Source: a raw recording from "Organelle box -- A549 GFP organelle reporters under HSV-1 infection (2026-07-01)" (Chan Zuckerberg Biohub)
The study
Live A549 human lung adenocarcinoma cells, each well carrying one GFP-tagged organelle marker, are filmed uninfected or after adding mCherry-tagged herpes simplex virus 1 (HSV-1) at MOI 3.

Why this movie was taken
It is one field of many in a systematic collection, not chosen for what it shows. This is infected well B1 (16 fields); the uninfected control with this marker is well A1 (9 fields). Fields of one well may overlap and are not independent replicates. Four panels show the same field: top left, GFP-NPM1 (nucleolus marker), maximum projection that may not span the cells' whole depth; top right, label-free phase, one plane; bottom left, the virus's mCherry, which fills infected cells, one plane; bottom right, Hoechst (DNA), one plane. Spinning-disk confocal, 0.351 µm per pixel. Only 7 frames, at 0, 3, 6, 9, 12, 15 and 18 h after virus was added, so cells can move, divide or detach unseen between frames. Contrast is fixed, fluorescence is shown with gamma 0.7 and the brightest parts can saturate; bleaching, drift and focus are not corrected.

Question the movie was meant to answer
Do the NPM1 signal, the DNA stain, cell shape and viral mCherry change over 18 h after virus is added, and if so when and in which cells?

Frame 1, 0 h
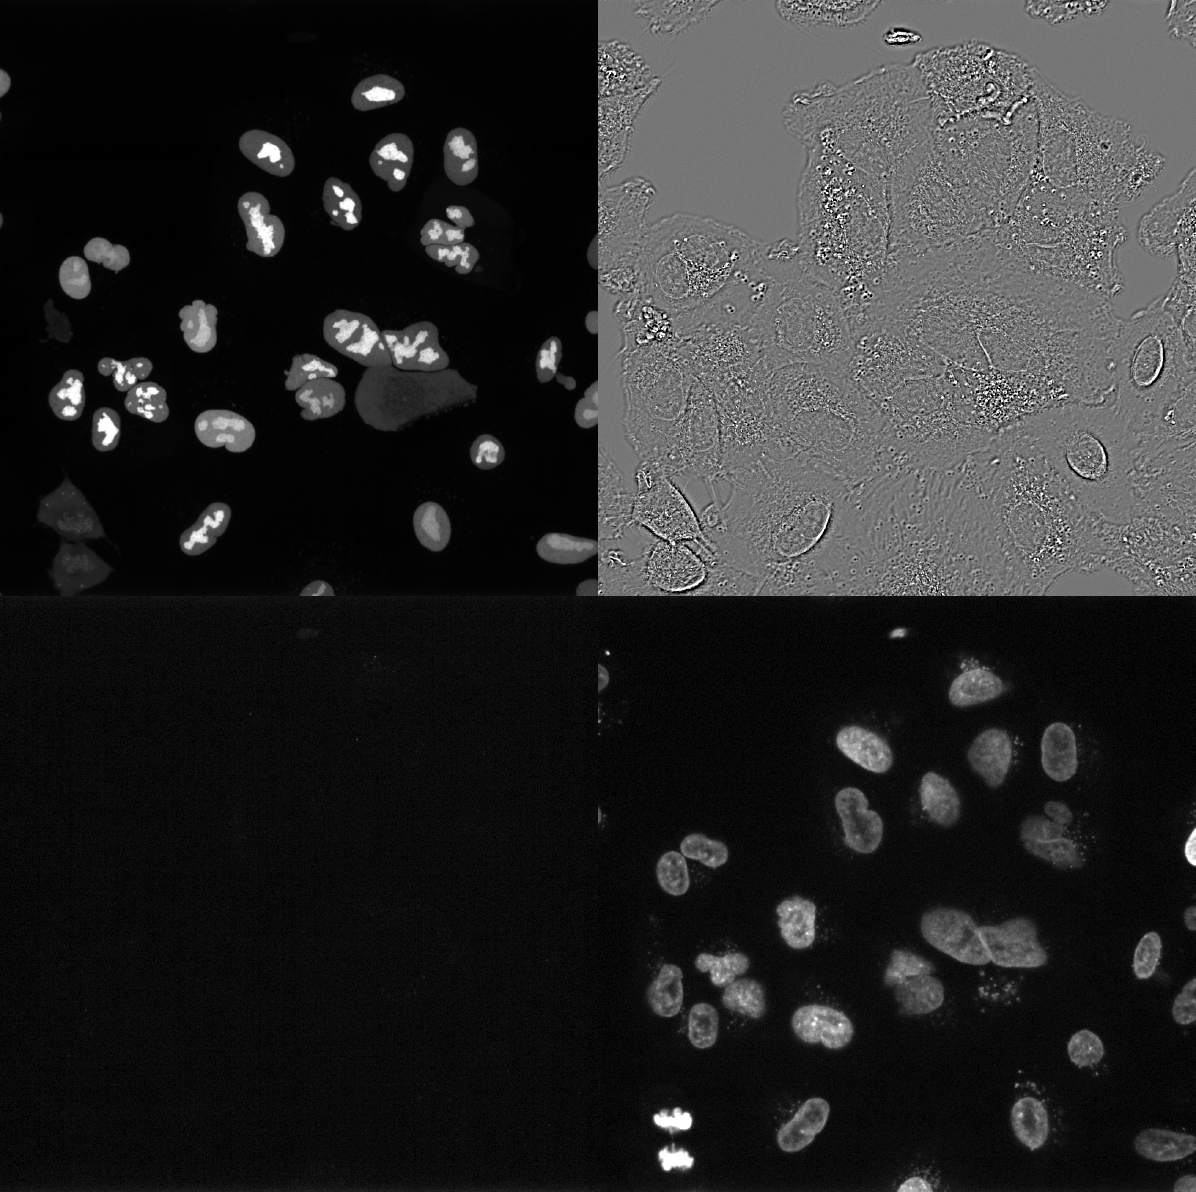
These A549 cells are a spread epithelial sheet whose nucleoli, the sites of rRNA transcription and ribosome assembly, are marked by NPM1. NPM1 is a multivalent RNA-binding protein that concentrates in the granular outer layer of the nucleolus and exchanges with the nucleoplasm, so its distribution reports how well that condensate is holding together. HSV-1 replicates its DNA in the nucleus. In other work its expanding replication compartments drive host chromatin to the nuclear edge (PMC6832731), and a viral protein, UL24, takes part in moving NPM1 out of nucleoli and can do so without other viral proteins (PMC3019417). The two changes therefore need not share a cause or a time. The experiment asks when they happen here, and in which cells, with mCherry marking viral gene expression.

At 0 h the cells look uninfected: mCherry is essentially absent, as expected before viral genes are expressed. Most nuclei hold compact, irregular NPM1 nucleoli above a weaker nucleoplasmic pool, though in some, especially a close nuclear pair, the contrast is already low, so cells differ before infection shows. Hoechst-stained chromatin fills the nuclei, several of them lobed or closely paired. One cell is in late mitosis, with two condensed chromosome sets separated and NPM1 spread through both halves, because nucleoli disassemble at division. Another cell, beside a large nuclear pair, also has diffuse NPM1 but no clear nucleus in the Hoechst plane; its state is uncertain. Diffuse NPM1 alone therefore cannot indicate infection.

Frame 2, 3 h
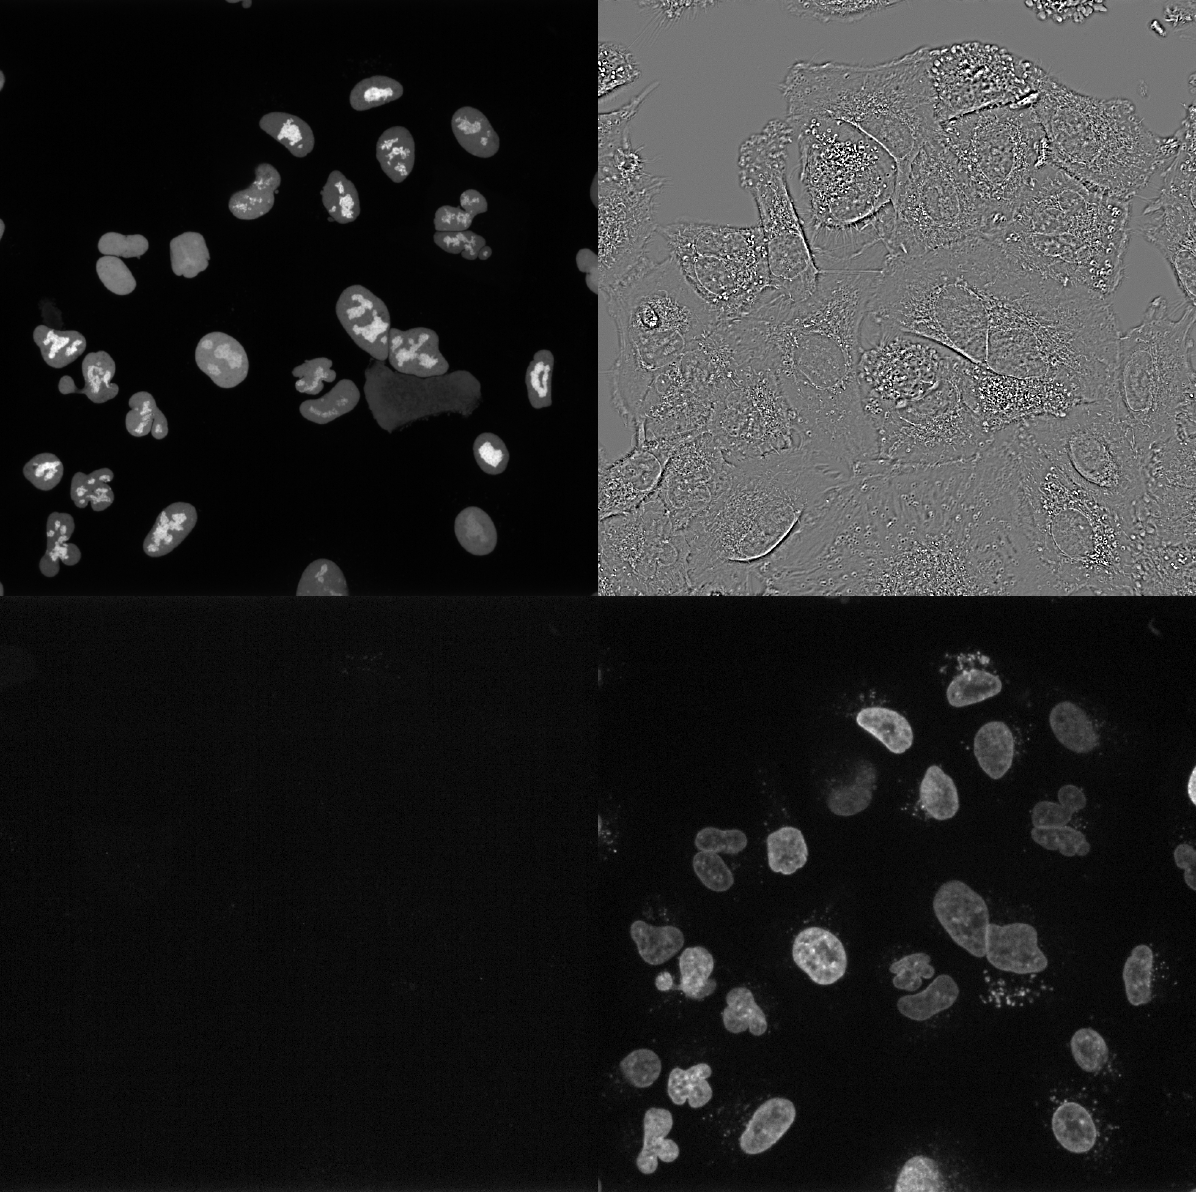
NPM1 is leaving the nucleoli of some cells for the nucleoplasm, but unevenly. A close nuclear pair and a neighbouring lobed nucleus, both already low in contrast, are now almost uniformly filled with NPM1. Other nuclei have exchanged compact nucleoli for dimmer, broken granules. The typical nucleolar-to-nucleoplasmic NPM1 ratio falls from about 4.4 to 3.1 while the nucleoplasmic level holds steady. Bleaching alone would dim both pools, and in the uninfected well the ratio stays near 4.8, so this loss probably reflects a condensate weakened by exposure to the virus. Large nucleoli persist elsewhere, including in the large nuclear pair.

Viral gene expression is only just detectable: mCherry is weak in one cell cut off at the field edge and barely above background in the paired-nucleus cell. Most cells with fading nucleoli have no reporter, so they may be infected but not yet expressing enough mCherry to see, or stressed by the inoculum.

Two cells have become rounder and more granular, and both contain nuclei with weakened nucleoli. One nucleus is blurred in Hoechst, probably because rounding lifted it out of plane. The dividing cell has probably produced the two lobed nuclei nearby, which have rebuilt several small nucleoli. The diffuse-NPM1 cell still shows no clear nucleus, making brief mitosis unlikely.

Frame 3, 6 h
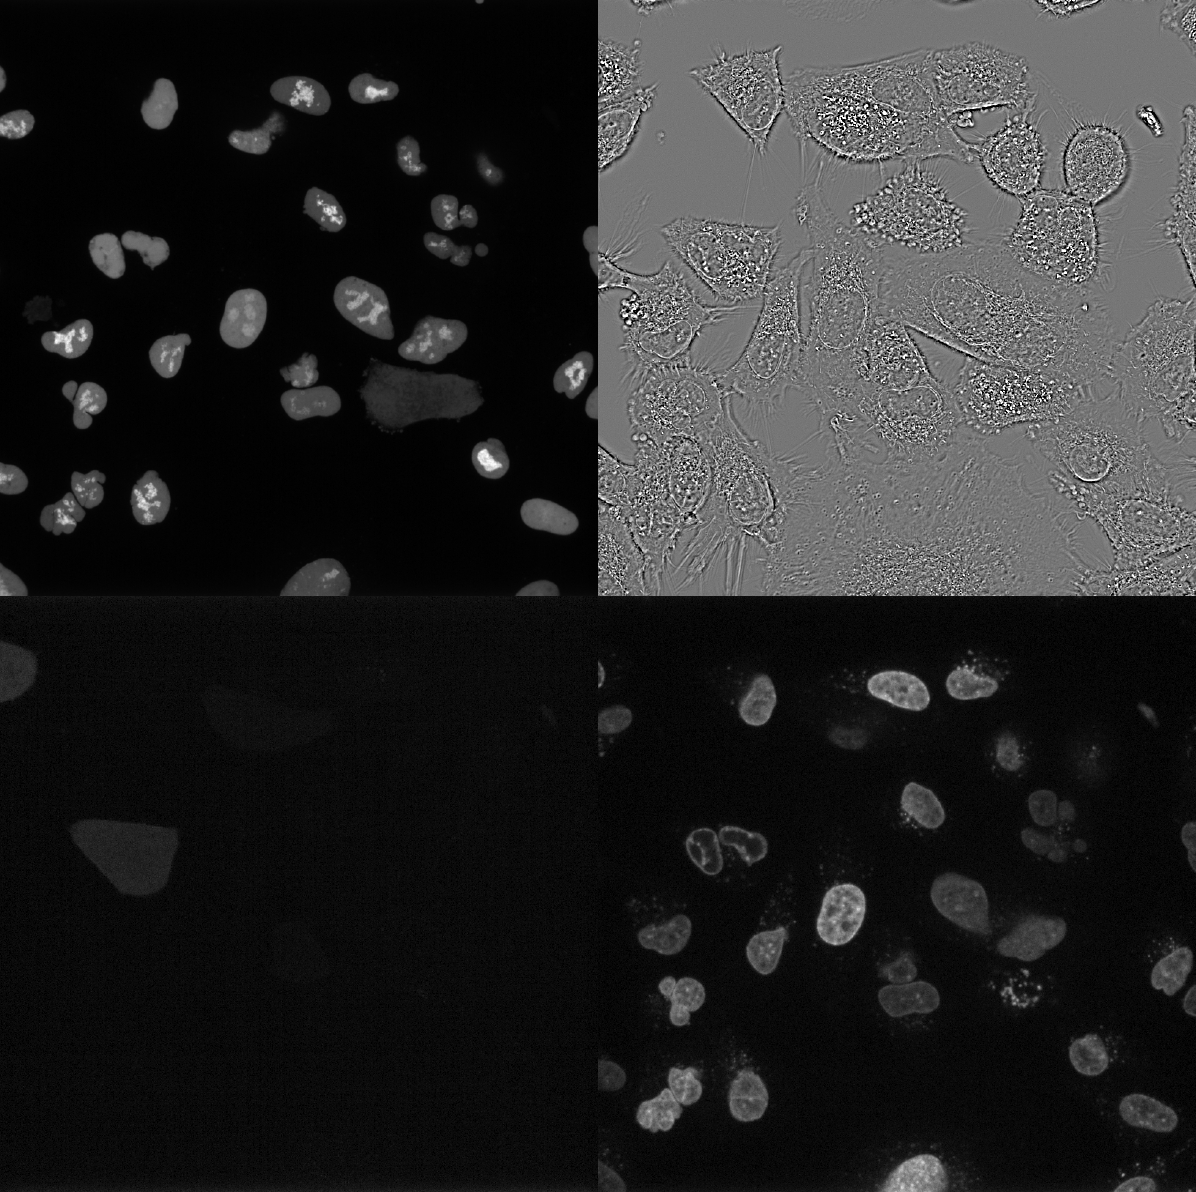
HSV-1 has reached the stage of remodelling the nucleus in at least one cell. The close nuclear pair whose NPM1 was already dispersed now lies in the clearest fully visible mCherry-positive cell, and its DNA stain has withdrawn to the nuclear rim, leaving dark interiors. This probably reflects viral replication compartments pushing chromatin outward. NPM1 was uniform here at 3 h, when the reporter was barely detectable and chromatin still filled the nuclei, so dispersal came before margination. Its place relative to the start of viral expression stays open, because this pair had weak nucleoli from the outset.

mCherry is also faint in both granular, rounded cells noted at 3 h, strengthening that link. Another positive cell is cut off at the field edge. Two other nuclei also have uniform NPM1 without clear mCherry: one is probably the lobed nucleus dispersed at 3 h, whose cell has migrated up to the edge of the opening sheet. They may be at an earlier stage, but this is not proven.

Cell retraction is wider than reporter expression: the sheet has opened, and several mCherry-negative cells have rounded up on fine retraction fibres. Uninfected cells stay spread and fill their gaps over the same hours, so this is a response to the inoculum, either early infection or stress caused by it. Many neighbours keep bright nucleoli, so infection is asynchronous. The diffuse-NPM1 cell remains unchanged and mCherry-negative.

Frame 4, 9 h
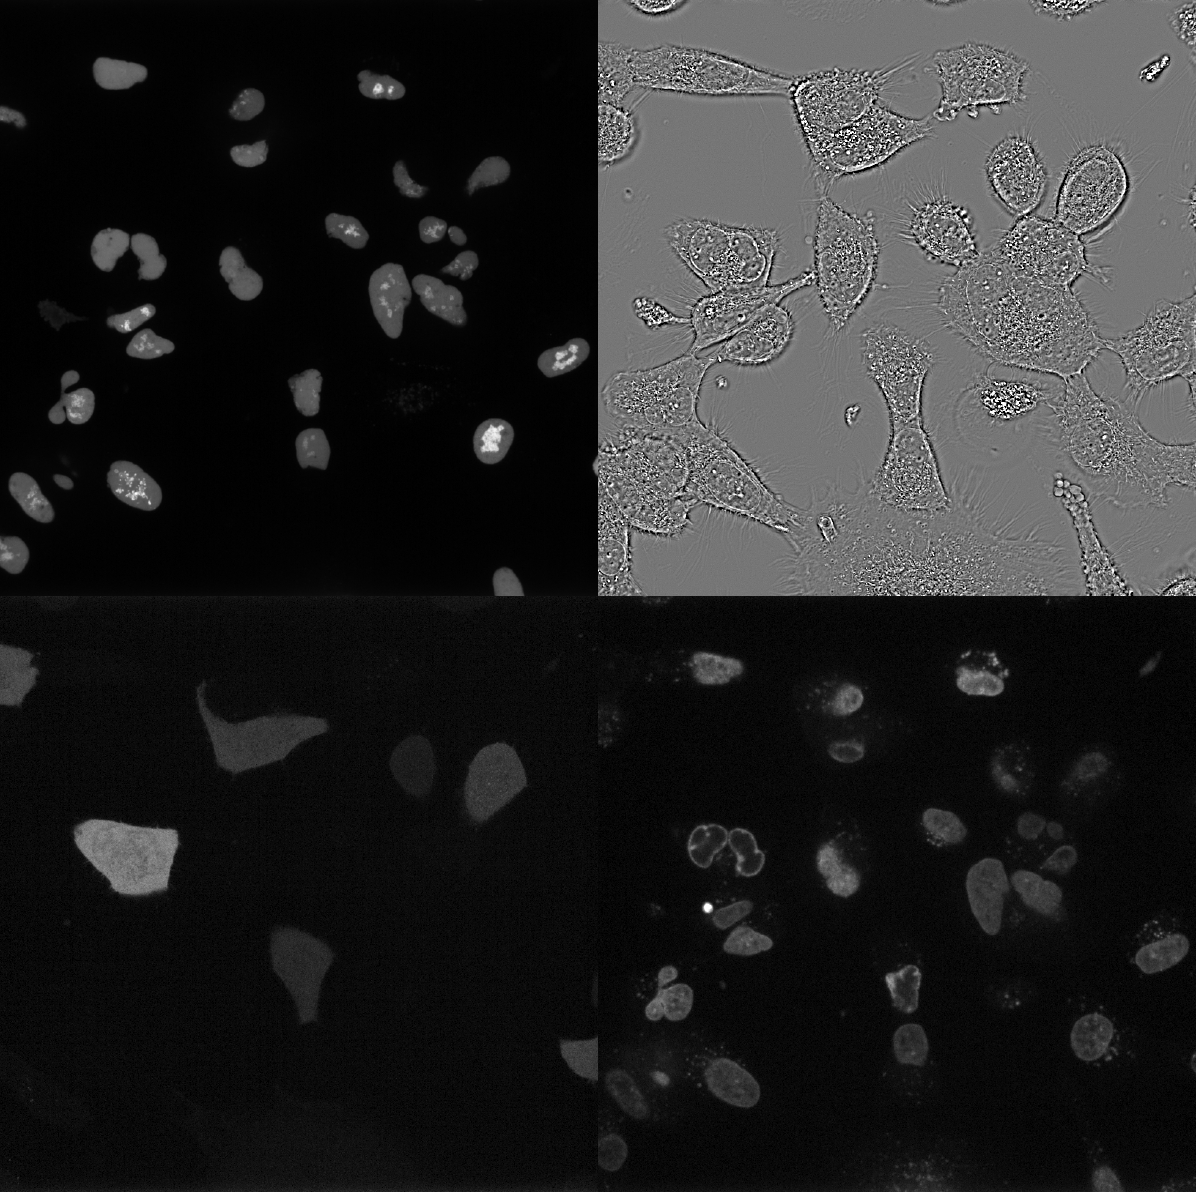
HSV-1 gene expression is now rising steeply and, in mCherry-positive cells, nuclear remodelling accompanies or follows it. The paired-nucleus cell is much brighter for mCherry; its nuclei look fuller, with Hoechst confined to a thin rim around dark interiors and NPM1 still evenly dispersed, consistent with growing replication compartments. Both rounded cells that were faint at 6 h are brighter. Their chromatin is now partly at the nuclear edge, and only small NPM1 remnants persist. Two rounded cells have newly become positive, one with NPM1 now nearly uniform. The upper spread cell, its nucleus uniform since 3 h, and the very large cell at the lower edge are just becoming detectable.

NPM1 dispersal is not tied strictly to the reporter. A large nucleus that still had soft nucleoli at 6 h has become lobed and uniform as its cell narrowed, without mCherry. The nucleus of an elongated cell, uniform since 6 h, also has no clear reporter, and the large mCherry-negative nuclear pair has lost its bar-like nucleoli for smaller granules. Early infection or stress could explain these. A few neighbours keep large, bright nucleoli.

The diffuse-NPM1 cell has probably died: its NPM1 is nearly gone, leaving a shrunken granular remnant within a faint halo, as if its membrane ruptured. It never showed mCherry, so viral killing is unproven. Retraction has opened the sheet further.

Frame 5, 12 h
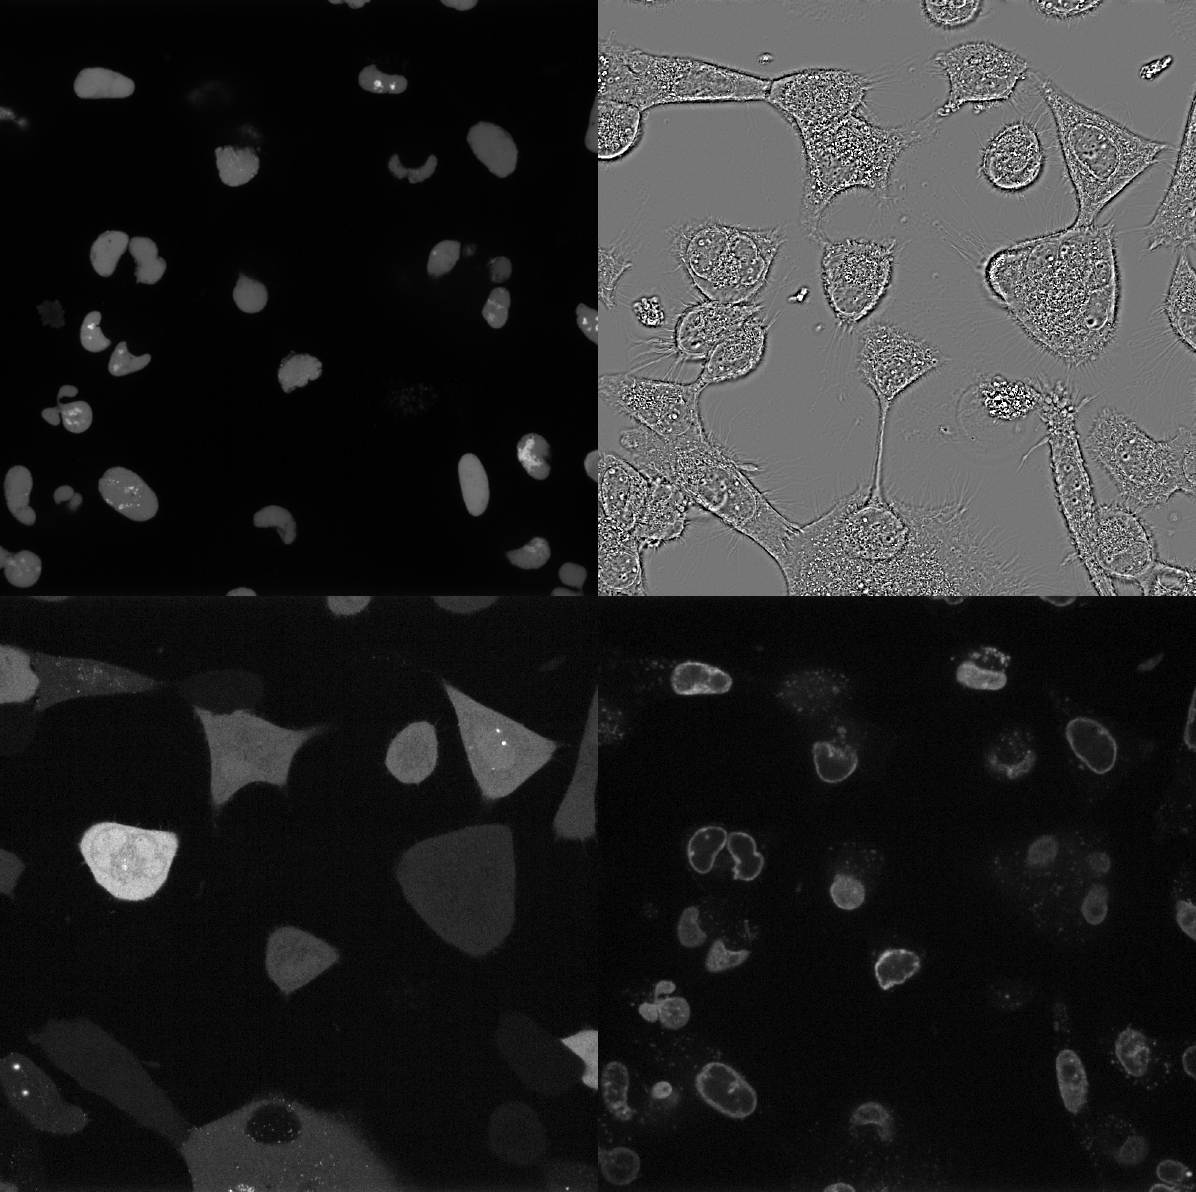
Infection is now widespread: most cells in view express mCherry, and the paired-nucleus cell is brightest. The best evidence for order comes from the upper spread cell. Its NPM1 has been uniform since 3 h while mCherry was absent until a trace at 9 h, and it now has clear reporter and marginated chromatin, supporting early NPM1 dispersal. Yet the lobed nucleus dispersed since 9 h and the elongated cell's nucleus remain mCherry-negative, so stress or delayed expression is still possible. A small cell perched on the very large lower cell likewise has nearly uniform NPM1 but stands out as a dark gap in its host's mCherry. The long lower cell shows another order: its chromatin is already at the rim while NPM1 granules persist and mCherry is still faint.

One positive cell that was rounded at 9 h has re-spread. Its nucleus is enlarged, with NPM1 uniform, Hoechst at the rim and two mCherry puncta over it, perhaps viral protein assemblies. Rounding is therefore reversible and does not by itself mean death.

Several nuclei have become crescents, including two bright-nucleolus neighbours of the paired-nucleus cell, suggesting mechanical indentation as cells contract. The group around the large nuclear pair has contracted into a compact, weakly positive mass; its nuclei cannot be matched individually, so fusion is unproven. One neighbour keeps bright nucleoli despite faint mCherry.

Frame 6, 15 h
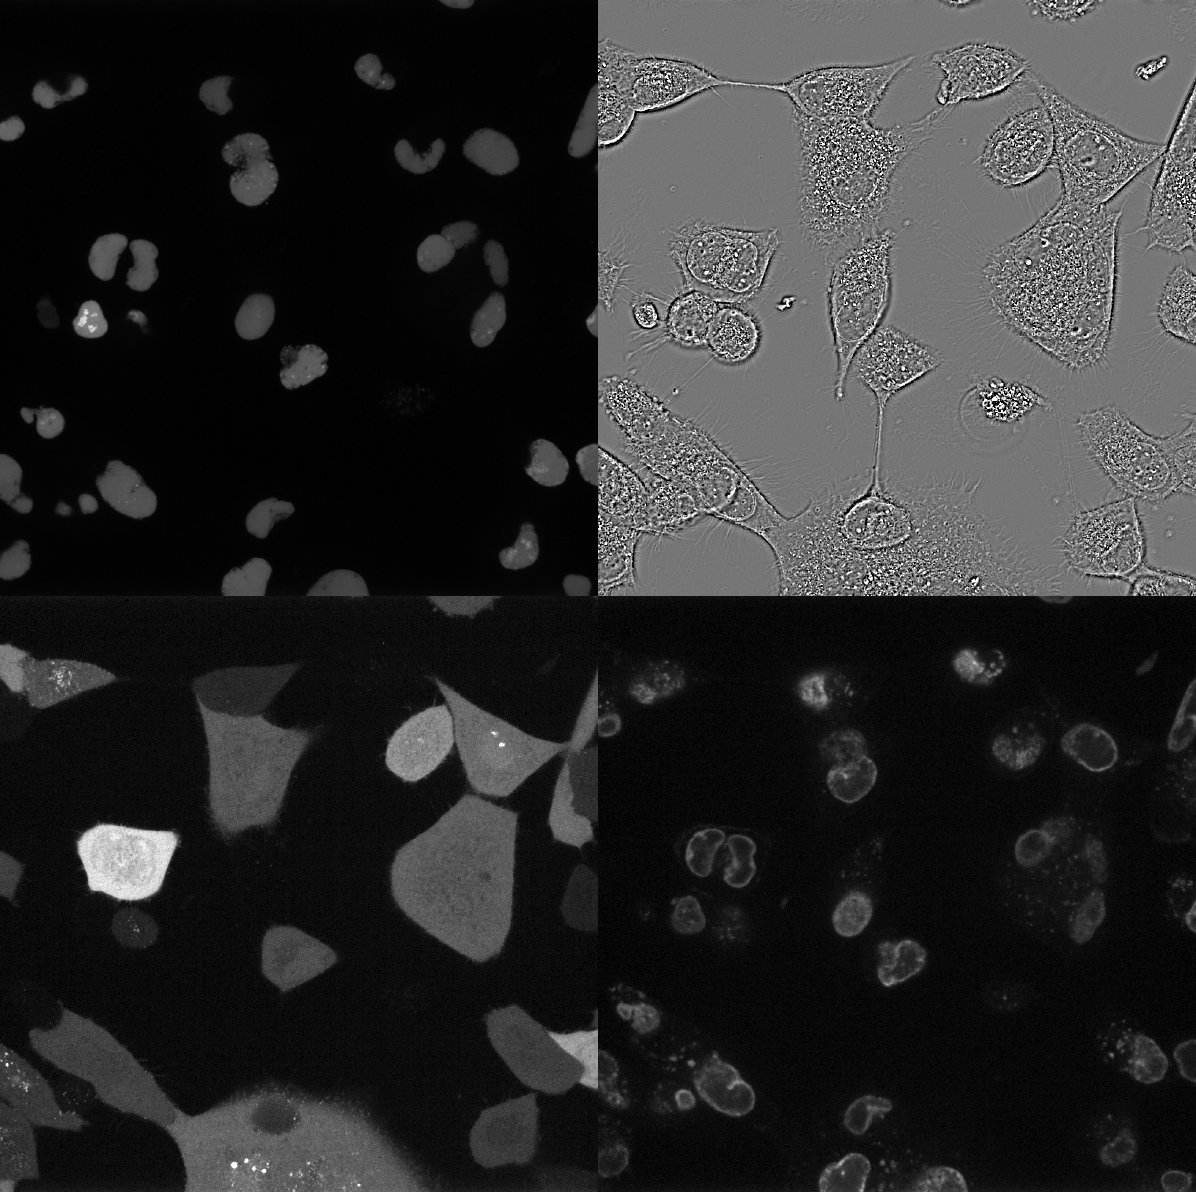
HSV-1 gene expression is still deepening, and the nucleoli that had held out are now failing. The oval nucleus of the long lower cell and the neighbour noted for bright nucleoli were both faintly mCherry-positive at 12 h. As the reporter rose, the first lost nearly all its NPM1 granules and the second kept only weak remnants. In the neighbour most of the loss came after reporter was visible; in the long cell NPM1 contrast had already halved when reporter first appeared, so the two ran side by side. NPM1 dispersal thus does not have a fixed order relative to mCherry.

Two adjoining cells that have rounded up make a useful contrast: the mCherry-negative one keeps bright nucleoli, while its weakly positive partner retains little NPM1 in view. Against a simple link, the lobed-nucleus cell has stretched out alive, still dispersed and mCherry-negative, so stress or blocked infection remains possible.

The compact multinucleate mass has brightened evenly, with no internal boundaries, and at least one nucleus has rimmed chromatin. Shared cytoplasm, perhaps through fusion, is now more plausible. The mCherry-negative elongated cell is gone from its place; whether it detached or migrated is unknown.

